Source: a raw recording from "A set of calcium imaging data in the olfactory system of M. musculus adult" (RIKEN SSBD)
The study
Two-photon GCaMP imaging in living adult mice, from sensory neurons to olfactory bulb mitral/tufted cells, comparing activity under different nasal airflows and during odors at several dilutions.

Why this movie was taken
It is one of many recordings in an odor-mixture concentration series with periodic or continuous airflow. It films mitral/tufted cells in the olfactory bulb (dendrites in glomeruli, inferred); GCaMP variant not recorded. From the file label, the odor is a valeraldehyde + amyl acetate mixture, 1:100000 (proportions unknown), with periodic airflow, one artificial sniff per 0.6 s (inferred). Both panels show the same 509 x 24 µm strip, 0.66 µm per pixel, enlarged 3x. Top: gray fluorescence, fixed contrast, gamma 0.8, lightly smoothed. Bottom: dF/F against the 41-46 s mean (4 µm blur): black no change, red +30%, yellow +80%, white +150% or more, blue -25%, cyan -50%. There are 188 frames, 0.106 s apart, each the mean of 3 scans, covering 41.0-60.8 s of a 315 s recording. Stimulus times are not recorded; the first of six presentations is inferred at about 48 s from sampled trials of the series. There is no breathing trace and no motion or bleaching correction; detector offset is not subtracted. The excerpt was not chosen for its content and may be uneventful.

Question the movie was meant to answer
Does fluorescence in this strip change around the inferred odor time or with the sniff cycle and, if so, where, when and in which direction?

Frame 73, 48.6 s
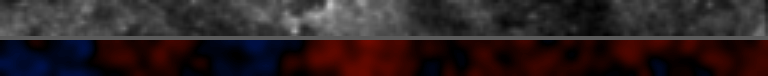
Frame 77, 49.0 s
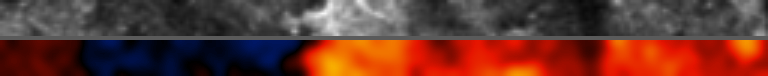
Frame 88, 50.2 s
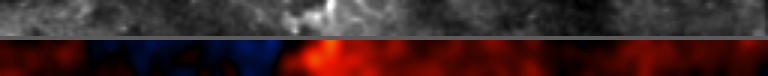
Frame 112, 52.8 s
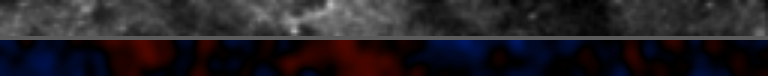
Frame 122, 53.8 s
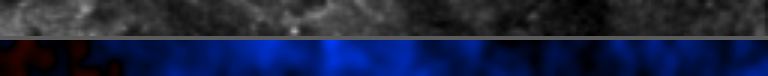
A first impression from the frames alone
One border process keeps raised calcium about a second after its glomerular patch has recovered, and the residual focus shifts outward along it. Seen: at 50.2 s the strongest residual signal is in the bright patch core and the inner part of the process. At 50.5 s it is in the outer part of the process, and at 51.2 s an isolated focus remains there while the patch is near baseline. It is still raised at 52.2 s. The focus moves roughly 15-20 µm away from the core. Neighbouring tissue loses about 90% of its response within 0.3 s, so indicator kinetics shared by all the tissue cannot explain it. Inference: this could be a single mitral, tufted or juxtaglomerular dendrite with persistent firing, a regenerative or NMDA-dependent plateau, slow calcium clearance in a thin branch, or calcium spreading outward. Persistent activity in one identified process inside a fast glomerulus would be worth knowing.

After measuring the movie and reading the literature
A small structure stays active after odor ends
After one brief smell, one small Y-shaped structure at the edge of a mouse smell-processing unit stays bright one to two seconds longer than its surroundings in both recordings with pulsed airflow, but not in the single recording with steady airflow, and nothing is seen travelling along it.

What could not be tested comes first: there are no spikes, no repeat odor presentations within a recording, no cell tracing and no continuous-airflow movie at a well-matched focus. The cause is therefore inferred. The count is one structure, one presentation per movie, three movies.

A glomerulus in the olfactory bulb pools input from one type of smell receptor and passes it to a few mitral and tufted cells. When a brief odor stops, do all parts fall silent together? Here one does not. A small Y-shaped structure at the edge of the bright patch stays above its ordinary sniff level for one to two seconds.

The stills mixed this tail with a strong 0.6 s sniff rhythm. With the rhythm removed, the outer structure decays with a time constant of 1.10 s, against 0.24 s for the patch. Sniffs 2-5 exceed the ordinary level by 35, 21, 11 and 12% (z 9.5 to 2.9). Of 105 responding tiles along the strip, the only four with a clear tail lie at this structure. Motion is sub-pixel, and display gamma makes no difference.

The claimed outward movement is not there. The outer part rises with the odor and then falls; the late signal forms stationary lobes, and the inner part fades faster.

The tail repeats at the same place in movie 30, also periodic airflow (0.91 against 0.27 s), and is absent in movie 29, continuous airflow (1.4 against a null spread of 1.5). So it is present in 2 of 2 periodic movies and 0 of 1 continuous. A slow-clearance kernel fitted on the main movie predicts movie 30, but predicts 19.0 in movie 29 where 2.5 is seen. That speaks against fixed slow clearance. Two results weaken it: the kernel also overpredicts movie 29's odor peak (73.8 against 41.3), and movie 29 matches the main image less well (0.90 against 0.95 locally, 0.80 against 0.92 more widely), with ring-like outlines here. A different compartment may be in focus.

The best reading, at about even odds, is a neurite or cell whose response outlasts its neighbours', perhaps helped by slow odor washout between sniffs. Slow clearance in a thicker compartment is the main rival. A plateau cannot be tested.

Sister tufted cells of one glomerulus already differ in response duration (PMC6597857), and slow returns after odor offset are known for glomerular glutamate (PMC8059884). What is left is this one local tail and its possible dependence on airflow. The record does not mention it; the source paper could not be read. The deciding test is both airflow modes at one focal plane over all six presentations.

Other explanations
1. Slower calcium/indicator clearance in a soma or thick compartment, about 0.33. For: smooth decline; patch plus one slow kernel (tau 1.15-1.3 s) fits both periodic movies (rmse 5.4-6.6 against 19-20 for patch alone); raised troughs; ring-like outlines compatible with somata. Against: predicts 19.0 in movie 29 where 2.5 is seen, unless another compartment is in focus there. Focus was compared (0.90 against 0.95), which weakens but does not remove this escape.
2. Regenerative/NMDA plateau or persistent firing in that branch, about 0.1. For: a flat stretch at 50.3-50.6 s in both periodic movies (49, 54, 53 and 55, 64, 59). Against: it coincides with the third sniff and then decays without a step. Not testable without spikes.
3. Outward spread of calcium or moving focus, about 0.02. Against: no delayed outer rise; stationary lobes.
4. Artefact, about 0.05 for the tail. Motion: shift sd 0.18 px, at most 0.4 px. Averaging of 3 scans and smoothing cannot lengthen one place selectively to ~1 s. Gamma of the display: ratio outer/patch 0.30/0.04, 0.29/0.03, 0.28/0.03 for gamma 1.0, 1.25, 1.5. Sniff removal: tail remains without the harmonic model. Maximum/strip projection does not apply, but out-of-plane overlap can mix compartments.

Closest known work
Nearest opened: PMC6597857, two-photon GCaMP6f with artificial inhalation; sister tufted cells of one glomerulus differ in rise time and duration, shown beside the glomerular signal (Fig. 7E-F). Same: different durations among output cells of one glomerulus. Left as new: a tail after a brief odor in one small structure at a glomerular edge, seen in two periodic-airflow movies and not in one continuous movie.
PMC8059884 (opened): glomerular glutamate onto mitral/tufted dendrites includes prolonged increases returning slowly to baseline after odor offset; whole glomeruli, not one process. It cites Matsumoto 2009 (persistent mitral discharge) and Patterson 2013 (odor afterimage); neither was read (PMC3761593 unavailable).
PMC5890244 (opened, one keyword passage; abstract): sister M72 mitral/tufted cells with diverse timing, spikes.
PMC3578271 (opened, keyword passages): juxtaglomerular OFF responders; here the signal only decays.
PMC3610170 (opened, keyword passages): apparent offset responses can arise from sniff changes.
PMC12044044 (abstract only): long-lasting excitation by CCK tufted cells; a lead only.

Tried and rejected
Outward travelling focus: no delayed outer rise. Motion: sub-pixel. Sniff aliasing as sole cause: tail survives cycle removal and per-sniff averaging. Display gamma as cause: no effect. Tail common across the strip: no, 4, 1 and 0 of 105 responding tiles in main, 30 and 29, all at this structure. Dark tissue at x about 560-600: large dF/F only because baseline is near zero, z about 3. Intensity centroid as movement test: moves about 5 um but is dominated by neuropil and unstable late. Tail from raised sniff peaks only: troughs are raised too. One fixed slow kernel for all movies: fails in movie 29 for tail and peak. Movies 31 and 28: not available.

